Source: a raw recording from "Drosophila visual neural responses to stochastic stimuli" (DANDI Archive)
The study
The authors manipulate ion channel expression in single neuron types of the Drosophila motion-detection circuit, to ask how the timing of excitatory and inhibitory inputs sets the speed tuning of motion detection. T4 (light edges) receives excitation from Mi1 and Tm3 and inhibition from Mi4 and CT1.

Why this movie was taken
It is one of many recordings of visual responses in individual cell types. A living female fly with RNAi against the calcium channel cacophony in Mi1 is imaged by two-photon microscopy (930 nm) in the optic lobe. The imaged cells are Tm3, not Mi1; they carry GCaMP6f (brighter when calcium rises). One greyscale panel. The session used visual stimuli, but what was shown in this clip, and when, is not stored. Clip: 0 to 59.69 s, 195 frames, about 0.31 s apart, each averaging 4 raw frames (2897-3676 of 11577), which blurs fast signals. Times assume 13 Hz; the series header says 3 Hz, taken as an error. Frames appear already motion-corrected (black margins and jumps possible); 1 px smoothing, fixed contrast, 2x enlargement. Stripes or uniform flicker are probably stray stimulus light. No scale; no structures labelled.

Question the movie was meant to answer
Does fluorescence of the Tm3 neurons change during the visual session and, if so, where and with what time course?

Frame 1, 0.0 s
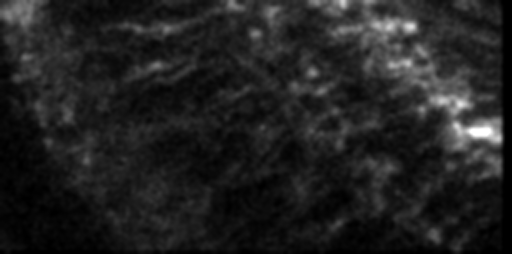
Tm3 neurons are columnar cells of the fly medulla, repeated across the visual map. In other work, each receives glutamatergic input from L1, and light increments raise Tm3 calcium, so the sign is inverted. Glutamate-gated chloride channels contribute, but Tm3 withstands loss of GluClα in itself alone, so the inversion is spread over several synapses [PMC6845231]. Tm3 has dendrites in layers M1 and M5 and output in M9/10 [PMC6845231], where it supplies putatively cholinergic excitation to T4 alongside Mi1 [PMC5435463]; it also continues to the lobula. Here cacophony, the main presynaptic calcium channel, is knocked down in Mi1, which should weaken Mi1's transmitter release. Tm3 keeps its own channel, so any change in its responses would have to come through the network.

At the start, GCaMP6f is strongest in an oblique band of patchy swellings, one of them saturated. They are probably varicosities in one neuropil layer; I call the largest ones terminals for short, although nothing here separates input from output arbors. Thin, dim processes running through the middle are probably Tm3 neurites linking layers, and a faint diffuse zone at the opposite margin may be another arbor layer. I cannot assign layer numbers. One frame also cannot separate high calcium from abundant indicator, so the bright swellings are not yet evidence of activity, nor is this frame known to be a resting level.

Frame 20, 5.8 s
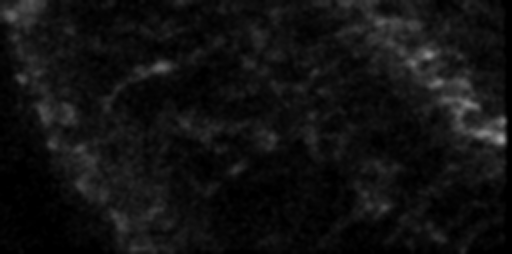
Tm3 calcium probably fluctuates in the first three seconds. GCaMP6f in the varicosity band falls by 0.9 s, rebounds to a peak at 1.8 s when several swellings saturate, and is low again by 3.1 to 3.4 s. The dip and rebound occur along the whole visible band, as expected if many columns share a luminance signal. The cell-free margin barely brightens, which argues against added stray light, although a proportional change in fluorescence is not excluded. If this is calcium, it would fit light-driven disinhibition of Tm3 downstream of L1, but without stimulus timing that link is a guess.

The tissue also shifts in depth: by 2.2 to 2.5 s the parallel neurites fade and a single curved process stands out. The shift cannot account for the whole later fall, because the largest terminals are still bright at 2.5 s in the new plane. They then lose more than half their signal by 3.4 s, while the curved process and the margin zone lose less than a third. Calcium clearance is therefore the better reading of this last part. From there to 5.8 s the band dims slowly with no further surge, so the opening frame was not a resting baseline.

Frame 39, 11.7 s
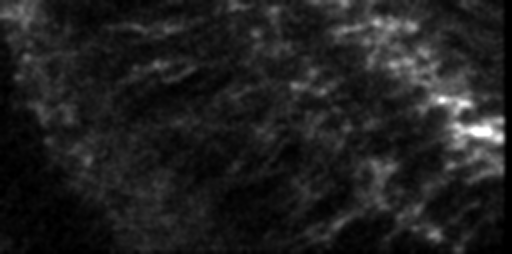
Tm3 calcium very probably rises twice here, in many arbors at once. GCaMP6f dims until 7.4 s, then nearly doubles within 0.3 s at 8.6 s in the varicosity band and the arbors and thin neurites between the layers, with a gain of about a half in the patchy arbors below the band and the margin zone. It stays at an uneven intermediate level until 10.8 s, drops almost to its low level at 11.1 s, and climbs again by 11.7 s, saturating the same terminals.

From 7.7 s the paired neurites and terminal clusters keep their outlines while their brightness changes, and the cell-free margin gains very little. Stray light or a jump to quite different arbors is therefore unlikely. The gain is shared by every compartment, however, so a proportional change from small axial movement could add to it. The curved process gives way to the paired neurites at about 7 s without any surge, so this change of plane does not by itself brighten the terminals.

A fast rise with slower, uneven decay across columns suits a shared luminance signal relayed through L1, with GCaMP6f kinetics stretching the fall. Stimulus timing is unknown, and without a control fly the effect of the Mi1 knockdown cannot be judged.

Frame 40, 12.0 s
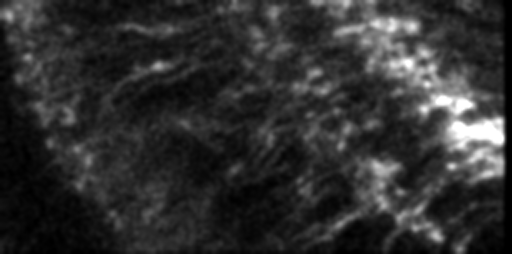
Tm3 calcium is probably still climbing, so the second rise noted at 11.7 s was caught on its way up. Within about 0.3 s, GCaMP6f spreads from small saturated cores to fill most of the brightest terminals. It gains about 60% along the varicosity band, nearly doubles in the patchy arbors, and strengthens in the neurites. Beaded arbors at the opposite margin brighten by more than half, so that zone takes part more than it seemed to before.

The terminals keep their positions and the cell-free region gains only slightly in absolute terms, which argues against stray light. The diffuse tissue inside the margin gains about 40%, however, and some neurites look sharper as the curved process starts to appear, so a focus shift or proportional gain may add to the rise.

Depolarization shared across columns, perhaps through L1 disinhibition, would open Tm3's own calcium channels in arbors and terminals together. The patchy arbors show the largest measurable relative gain; saturation hides the true peak in the terminals, so the two cannot be ranked.

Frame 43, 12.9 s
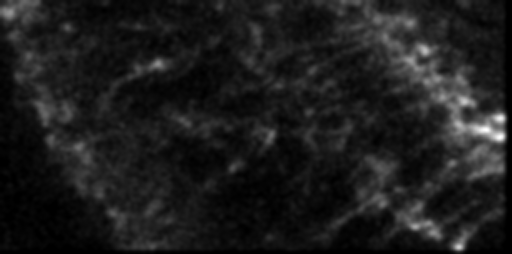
Tm3 calcium is probably falling from the second rise, whose peak lay at or close to 12.0 s. GCaMP6f drops sharply within 0.3 s in much of the varicosity band and the patchy arbors and keeps falling, to about half by 12.9 s. The most saturated terminals shrink to thin bright cores, though clipping hides their early decline.

The loss runs along the whole band, as expected if L1 inhibition returns or Tm3's response adapts, its calcium channels close and calcium is cleared. GCaMP6f's decay of a few tenths of a second would fit this pace.

The curved, beaded neurite and the margin arbor zone lose only about a fifth to a quarter, so a uniform loss of excitation light is unlikely. Focus contributes to the first step: the upper paired neurite fades and other fine neurites emerge as the curved one takes over by 12.3 s. Most of the terminals' fall comes after that, with the curved neurite in view throughout, which favours calcium clearance.

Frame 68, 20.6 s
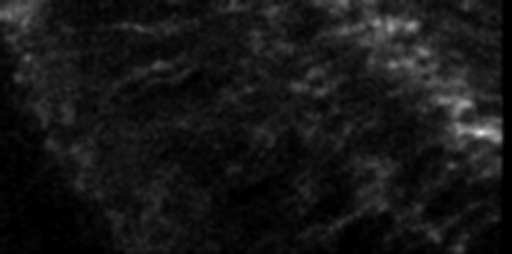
Tm3 calcium very probably finishes falling from the second rise by 13.5 to 14.2 s, then stays low until about 17.5 s. GCaMP6f drops in the varicosity band, the patchy arbors and the neurites beside the brightest terminals. The curved beaded neurite, the margin arbors and the terminal outlines stay in place, so focus explains this part of the fall less well than calcium clearance after depolarization ends. The curved neurite also dims much less than the terminals, perhaps because it has fewer calcium channels. This low stretch is a better resting reference for this plane than the opening frame.

By 17.5 s the plane has shifted again: paired neurites replace the curved one and the margin arbors fade. The band is still at its low level then, so the shift alone does not raise it. It recovers by about half from 17.5 to 19.7 s, unevenly and well short of the earlier peaks. Weak renewed Tm3 excitation is possible, but neurites, margin arbors and diffuse tissue gain by a similar proportion, so small axial movement could do the same and I would not count it as a third response.

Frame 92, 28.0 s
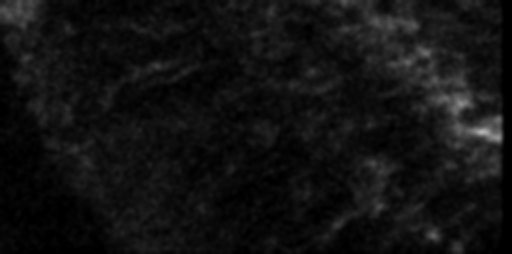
Tm3 calcium very probably surges a third time, reaching a plateau from 21.5 s with its maximum at 22.2 s, then returns to a low level by 24.3 s. GCaMP6f climbs along the whole varicosity band, saturating small parts of several terminals, and by similar proportions in the margin zone and diffuse tissue. The paired neurites and terminal outlines match those at 20.6 s until 21.8 s, and the cell-free margin gains little, so calcium entry during a depolarization shared across columns explains the rise better than stray light or a jump to other arbors.

The curved beaded neurite replaces the pair by 22.8 s, so depth shifts as the fall begins. The band keeps declining from 22.8 to 24.3 s with that neurite in view, to about half, while the neurite loses about a quarter; calcium clearance fits this part. Only a small flicker interrupts the low stretch from 24.3 to 28.0 s, near 26.8 s.

By 28.0 s the paired neurites have returned, yet the band stays dim, so that plane is not bright in itself. The strongest surges so far, at 1.8, 12.0 and 22.2 s, are about 10 s apart, which hints at a recurring drive; the 8.6 s rise would then be an early step of the second cycle.

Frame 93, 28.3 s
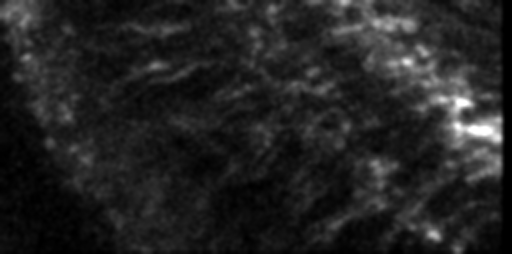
Tm3 neurons probably begin a fourth shared calcium rise. Within about 0.3 s, GCaMP6f slightly more than doubles along the whole varicosity band and saturates the largest terminals, and it roughly doubles in the patchy arbors, the beaded margin zone and the neurites. The paired neurites and main terminals keep their positions, and the cell-free region gains little in absolute terms, so a jump to quite different arbors or added stray light is unlikely.

A step this fast fits GCaMP6f following calcium entry as many columns depolarize together, perhaps through L1 disinhibition. The gain is largest in the terminals only in absolute terms. A near-equal doubling of terminals, neurites and arbors could mean that calcium rises throughout Tm3, but a proportional change in collected fluorescence would look the same.

Focus probably adds to it: fine neurites and a ring-like profile between the layers emerge sharply from a blurred view at 28.0 s. Whether the terminals stay bright and then decay in this plane will test the calcium reading.

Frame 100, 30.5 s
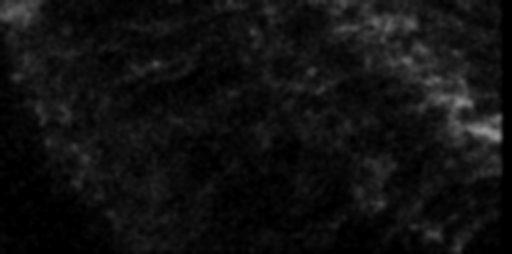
Tm3 calcium may rise and fall twice here, but the evidence for the fourth surge is now weaker. Instead of holding and then decaying, GCaMP6f in the varicosity band drops sharply by 28.6 s and further by 28.9 s. It recovers to a second, lower peak around 29.8 s, then falls to its lowest level of the interval at 30.5 s.

The paired neurites and main terminals remain recognisable, so no large plane change occurred. Repeated depolarization shared across columns, followed by calcium clearance within a few tenths of a second, is plausible for GCaMP6f. However, the last fall also roughly halves the signal in the neurites, patchy arbors, much of the margin zone and diffuse tissue, and blurs fine profiles. One corner patch of the margin zone dims less. Small axial tissue movement could explain much of this without any change in Tm3 activity.

The dark cell-free region argues against added stray light, but it cannot rule out a proportional gain or loss of fluorescence.

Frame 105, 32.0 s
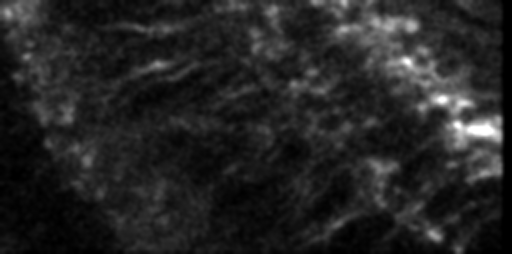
Tm3 calcium probably climbs again, in two steps. GCaMP6f nearly doubles along the varicosity band from 30.5 to 31.1 s, slips back by about a tenth at 31.4 s, holds at about that level at 31.7 s, then jumps by some 40% within 0.3 s to saturate several terminals at 32.0 s. Repeated depolarizations shared across columns could do this, the second adding calcium before the first has been cleared.

The paired neurites and main terminals stay recognisable throughout, so a large plane change is unlikely. However, neurites, margin arbors and diffuse tissue brighten by nearly the same proportion in both steps and sag with the band in the dip, and fine profiles sharpen at 32.0 s. Recovery from the blurred view at 30.5 s therefore probably supplies part of the gain, and the 31.4 s dip is small enough to be tissue movement. The patchy arbors gain somewhat more than the rest in the final step, which slightly favours calcium there, but whether the signal decays in this plane is not yet shown.

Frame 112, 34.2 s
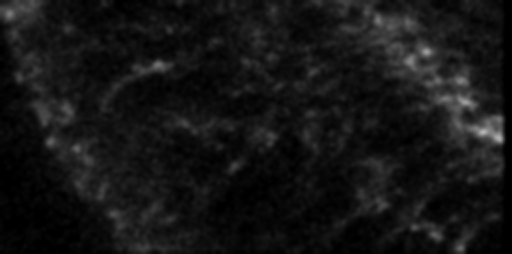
Tm3 calcium probably peaks near 32.3 s and then falls in two phases. GCaMP6f saturates more of the largest terminals at 32.3 s, so the final step noted at 32.0 s kept climbing. It then drops steeply along the varicosity band by 32.6 s. This decay does not happen in a constant plane: the curved neurite is already emerging at 32.3 s and replaces the paired ones by 32.6 s, so depth change probably exaggerates the fast drop.

The second phase is better evidence. From 32.6 to 33.5 s the band changes little, then it and the patchy arbors dim by 34.2 s, while the curved neurite and much of the margin zone hold nearly steady. A uniform loss of fluorescence would not spare them. Calcium clearance as shared depolarization wanes fits, although local focus change remains possible. A tail of over a second outlasts GCaMP6f's own decay, suggesting that calcium entry tapers rather than stopping abruptly.

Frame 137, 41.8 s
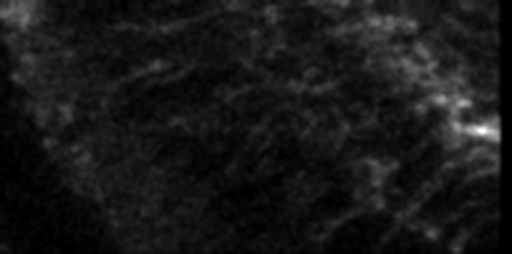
Tm3 calcium probably stays low until about 40.3 s apart from one brief rise, then begins another surge. With the curved neurite in view, the varicosity band holds at its low level to 36.9 s. At 37.2 s the paired neurites replace the curved one within about 0.3 s and the band brightens by roughly half, then decays to its low level by 38.5 s in the new plane. Because this rise coincides with the shift, and the margin zone and diffuse tissue brighten too, depth could explain it; weak, short-lived Tm3 excitation is the alternative. The margin arbors go on fading to 39.4 s.

The later rise is better supported, because the paired neurites stay in view throughout. GCaMP6f gains nearly half from 39.4 to 40.6 s along the band and in the patchy arbors, then jumps at 40.9 s, when the largest terminal saturates. It holds near that level to 41.5 s and sags by about a fifth at 41.8 s. Calcium entry shared across columns, sustained for about a second, fits. The neurites and margin zone rise by only slightly smaller proportions, and the view at 41.8 s is dim, so small axial movement may contribute to both the rise and the sag.

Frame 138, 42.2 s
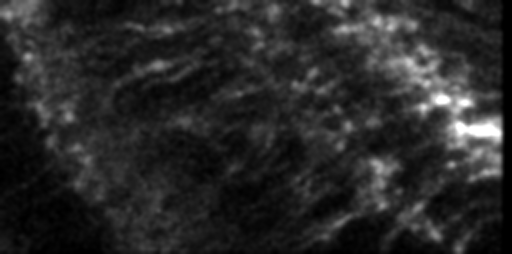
Tm3 calcium probably jumps across many columns at once, turning the uneven rise into a stronger shared surge. Within about 0.3 s, GCaMP6f nearly doubles along the whole varicosity band: the largest terminal saturates along most of its visible length, two neighbouring terminals saturate as well, and the upper band, which had sagged, brightens by about three quarters.

The main terminals and paired neurites keep their positions, so fast calcium entry during shared depolarization, perhaps through L1 disinhibition, fits. Focus probably contributes, because the paired neurites, margin arbors and diffuse tissue gain by almost the same proportion, and a process between the layers gives way to separate puncta. The patchy arbors gain slightly more, just over twofold. A calcium rise throughout Tm3 and a proportional fluorescence gain are therefore hard to tell apart in this single step. The terminals gain most in absolute terms, but clipping hides their relative gain; a decay in this plane would strengthen the calcium reading.

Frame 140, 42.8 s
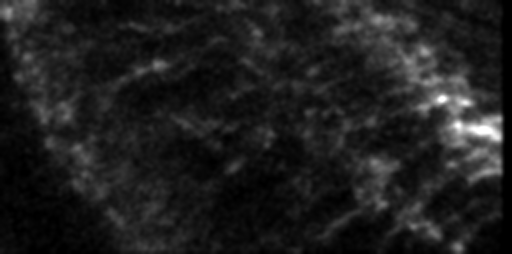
Tm3 calcium probably peaks close to 42.5 s, then begins to fall. Up to 42.5 s, GCaMP6f still climbs in the terminals: the largest stays saturated and its clipped area widens, its neighbours brighten, and so does the nearest patchy arbor. Meanwhile the upper neurite and some finer arbors dim slightly and the margin zone holds. A proportional fluorescence gain would not split them this way, so continued calcium entry in the terminals during shared depolarization is the better reading, although local focus could contribute.

The drop by 42.8 s is harder to interpret. The varicosity band and patchy arbors lose about a quarter to a third, and the largest terminal's saturation shrinks to a narrow core, while the lower neurite and margin zone lose nearly a fifth. The difference is small, so it hardly excludes a shared loss. One neurite of the pair also fades and other short processes emerge, so depth shifts within the same step, as it did after the 32.3 s peak. Calcium clearance as excitation wanes fits, but a decay in a constant plane has not yet been shown, and its speed is probably exaggerated.

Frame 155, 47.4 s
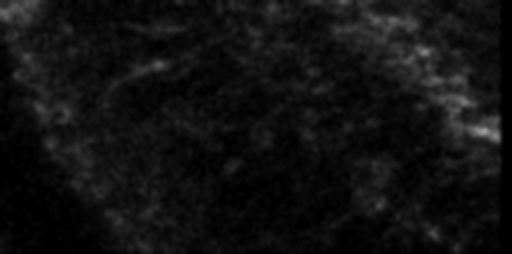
Tm3 calcium very probably finishes falling from the 42.5 s surge by about 44.9 s, then stays low to 47.4 s. GCaMP6f drops fastest up to 44.3 s in the varicosity band, where the largest terminal loses its saturated core. The patchy arbors and the neurites beside the terminals also fade, reaching a low level by 44.9 s.

The first part of the fall is confounded, because the curved neurite takes over from the paired ones by 43.1 s. From 43.7 to 44.9 s, however, that neurite and the terminal outlines persist, and it loses about a fifth of its signal while the largest terminals and patchy arbors lose about two fifths. This is close to the near-constant-plane decay I was missing, and it strengthens the calcium reading of this surge, although small focus wobbles remain, notably at 44.3 s.

A decline lasting over a second again suggests that excitation tapers, or that loaded terminals clear calcium slowly. The later plateau shows no comparable surge, so Tm3 excitation stays weak for at least two seconds.

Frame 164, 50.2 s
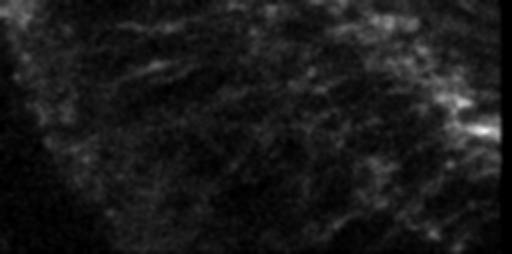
Tm3 calcium probably begins another rise near the end of this interval, weaker so far than the 42.5 s surge. The paired neurites have replaced the curved one by 47.7 s with the band still near its low level, so this plane is not bright in itself. GCaMP6f gains a little at 48.0 s, then dims by 48.6 s in the varicosity band, neurites, margin arbors and diffuse tissue together and stays low at 49.2 s, which suggests tissue movement or a proportional signal loss more than calcium clearance.

The main event comes at 49.5 s, when within about 0.3 s the signal grows by roughly half along the whole band. The margin zone and diffuse tissue gain about as much and the upper neurite more, so shared Tm3 depolarization and an axial shift that sharpens the view are both possible. Most of the gain persists: the band slips only slightly at 49.8 s and stays well above its earlier level at 50.2 s, with the largest terminal near saturation. Lasting elevation in a steady plane favours calcium entry, perhaps as shared excitation starts, but a clearer rise along the band is still needed.

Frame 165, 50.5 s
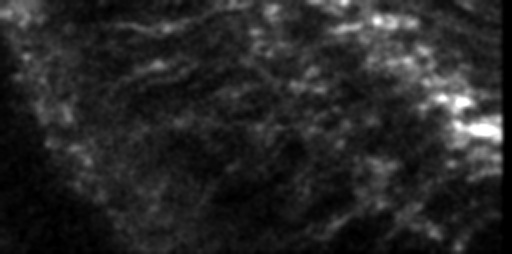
Tm3 calcium very probably surges across many columns here, so the elevation at 50.2 s was likely the start of a shared rise. Within about 0.3 s, GCaMP6f gains about 70% along the whole varicosity band: the largest terminal saturates over most of its visible length, its neighbours saturate in part, and the upper band and the arbors between the layers brighten. This is the spread along the band I was looking for.

The surge is not confined to the terminals. The paired neurites stay in place but brighten too, the upper one by some 60% and the lower by about 40%, and the margin zone, diffuse tissue and patchy arbors gain by about a half. Calcium rising throughout Tm3 during shared depolarization, perhaps after L1 disinhibition, would do this, but so could a proportional fluorescence gain, and this step alone cannot separate them. Focus probably adds some of the gain, since the upper neurite can be followed further and arbors blurred at 50.2 s resolve into puncta. Clipping hides the peak, and the decay is still to come.

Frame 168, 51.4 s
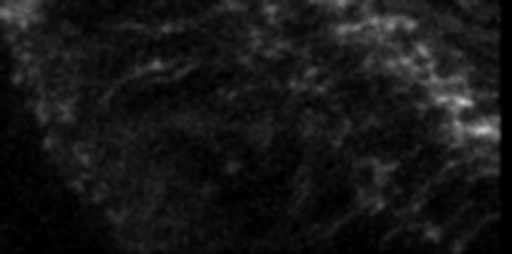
Tm3 calcium probably falls from the 50.5 s surge, fast at first and then more slowly. GCaMP6f drops by about a third along the whole varicosity band by 50.8 s, and the largest terminal's saturation shrinks to a core. The decline continues more gently to 51.4 s, when the largest terminal is at about half its 50.5 s level and none is clearly saturated, although the band stays brighter than most of the tissue. This fits calcium clearance as shared excitation ends, with clipping hiding the true size of the early drop.

The fall is shared by the other compartments, so focus or a proportional loss could contribute throughout. At 51.1 s the upper neurite is traceable again and the arbors resemble those at 50.5 s, which argues against a large plane change. But the upper neurite has lost nearly half of its signal, as the terminals have, and the lower neurite and margin zone more than a third. A calcium fall throughout Tm3 would look like this, so the selective loss that would exclude an optical cause is not seen here. The last step is also less secure, because the fine processes below the band sharpen as the plane shifts slightly.

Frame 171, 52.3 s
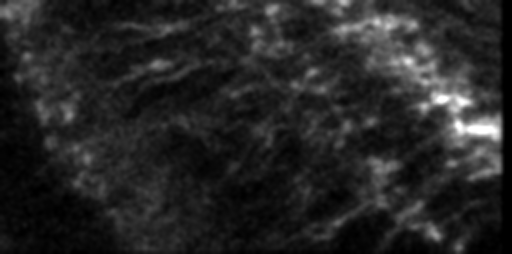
Tm3 calcium probably climbs again less than two seconds after the 50.5 s surge, in two steps like the rise before 32.3 s. GCaMP6f strengthens along the varicosity band by 51.7 s, when the largest terminal saturates again. It slips slightly at 52.0 s, then jumps by 52.3 s to saturate most of that terminal and its neighbours. Repeated depolarization shared across columns would fit, with new calcium entering before the last load is fully cleared.

The paired neurites and main terminals stay in place, but over the whole interval neurites, beaded margin arbors, processes below the band and diffuse tissue also gain by 60% or more, against a doubling in the largest terminal and patchy arbors, and fine profiles sharpen. Recovery from a dim, blurred view at 51.4 s therefore probably supplies part of the gain, and the final decline before it was probably exaggerated. The 52.0 s dip is small enough to be tissue movement. The terminals gain most in absolute terms, but clipping prevents a proportional comparison, so like the 50.5 s surge this one needs a selective decay to be secure.

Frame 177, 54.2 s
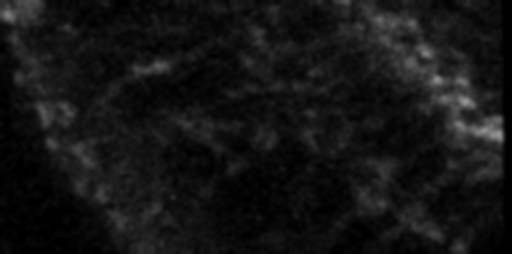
Tm3 calcium very probably peaks at about 52.6 s, stays near that level to 52.9 s, then decays over about a second. GCaMP6f climbs further by 52.6 s, with the largest terminal's saturated area widening and the patchy arbors gaining about a third, while the lower neurite and margin zone gain little and the upper neurite already fades. The curved neurite takes over by 52.9 s. From then to 53.8 s it and the margin arbors lose less than a quarter, while the largest terminal and patchy arbors lose more than half. Such selective loss, in one plane, fits calcium clearance as shared excitation tapers, and makes this surge one of the most secure. By 54.2 s the neurite fades a little too, so focus may add to the last step.

The main peaks (1.8, 12.0, 22.2, 32.3, 42.5 and 52.6 s) recur about every 10 s, assuming 13 Hz. A repeating stimulus is plausible. The tissue follows the same rhythm: the curved neurite takes over around each peak and gives way to the paired ones about 5 s later. That return crosses the same depths with the band dim or only modestly bright, so depth alone does not make the peaks, though movement may be evoked alongside the calcium and distort it.

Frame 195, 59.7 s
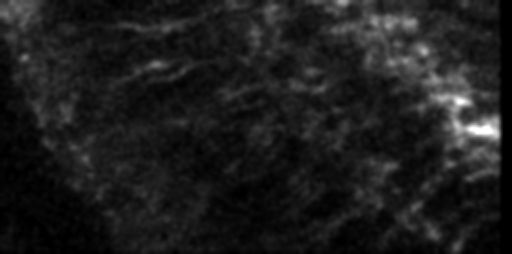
Tm3 calcium very probably stays low until about 59.4 s, then begins another surge as the clip ends. From 54.2 to 57.2 s, with the curved neurite still in view, GCaMP6f in the varicosity band drifts down slightly, with a small ripple near 55 s. By 57.8 s the paired neurites return and the band lifts a little, yet it remains dim at 58.8 s, so this plane alone does not produce a surge.

Between 59.4 and 59.7 s the largest terminal gains about 60% and saturates, its neighbour approaches saturation, and the upper band and patchy arbors gain about a third. Calcium entry during depolarization shared across columns fits. The margin zone and diffuse tissue also gain about a third and the paired neurites still more, so sharper focus or a proportional gain may contribute; only the largest terminal exceeds the rest of the tissue clearly.

This rise comes about 10 s after the step at 49.5 s, and the next main peak would be due near 62.7 s, so it may be an early step of the same cycle. The paired neurites also return roughly every 10 s, so movement remains entangled with the rhythm. Tm3 probably still responds despite Mi1 knockdown, but stimulus timing and controls are needed to show it.

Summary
Tm3 neurons relay light increments to T4. In other work, L1's signal is inverted through several inhibitory synapses, so light raises Tm3 calcium [PMC6845231]. Here, GCaMP6f in Tm3 very probably reports repeated calcium surges shared across many columns, with main peaks near 1.8, 12.0, 22.2, 32.3, 42.5 and 52.6 s. Earlier rises precede several of them (8.6, 28.3, 40.9 and 49.5 to 50.5 s), so most active phases last about two to five seconds; another begins at 59.7 s. Low stretches lie between them (about 13.5 to 17.5, 24.3 to 28.0, 34.5 to 40.3 with a brief rise at 37.2, 44.9 to 49.2 and 54.2 to 59.4 s).

Tissue depth alternates on the same rhythm: paired neurites accompany the rises, and a curved neurite takes over around each peak for about 5 s. Movement probably exaggerates many steps. A recurring light stimulus is a plausible driver, but it is not visible here.

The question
Partly answered. Tm3 fluorescence does change, about every 10 s, rising within 0.3 to 1 s and falling over one to two seconds. While the paired neurites are in view, band, neurites, margin arbors and diffuse tissue all gain about 2.2 to 2.7-fold, so those rises alone cannot separate calcium throughout Tm3 from a proportional optical gain. Calcium is still the best explanation. At 2.5 to 3.4, 33.5 to 34.2, 43.7 to 44.9 and 52.9 to 53.8 s, the terminals and patchy arbors dim far more than the curved neurite. The same change of plane, crossed in the opposite direction, leaves the band dim or, at 37.2 s, only modestly raised. Two other flies of this genotype and one with slowpoke RNAi in Tm3 also alternate between high and low Tm3 signal roughly every 10 s, which suggests a shared stimulus sequence. Clipping and frame averaging obscure true amplitudes and kinetics. Without stimulus times and flies with normal Mi1 and Tm3, neither visual drive nor an effect of Mi1 knockdown can be shown.

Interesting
Tm3 calcium often rises in steps about two to four seconds apart within one cycle (8.6 then 12.0 s; 28.3 then 32.3 s; 50.5 then 52.6 s). This could reflect luminance changes within a stimulus epoch or adaptation followed by renewed excitation. I am moderately sure of the pattern, not its cause. Aligning faster recordings to stimulus times, with L1 silenced, would test it.

Terminals and patchy arbors gain more than neurites in absolute terms, but in proportion they stand out only at some peaks and in the decays after them. Calcium entry may be concentrated there late in each surge, or depth changes may mimic this. Confidence is low to moderate. Ratioing unsaturated GCaMP6f to a red marker, with and without cacophony knockdown in Tm3, would separate these.

Tissue movement recurs with the calcium cycle. Stimuli might evoke body movement, behavioural state might modulate Tm3, or movement might create part of the signal. I am fairly sure of the coupling, unsure of its direction. Volumetric imaging with a red marker, behaviour video and dark trials would help.

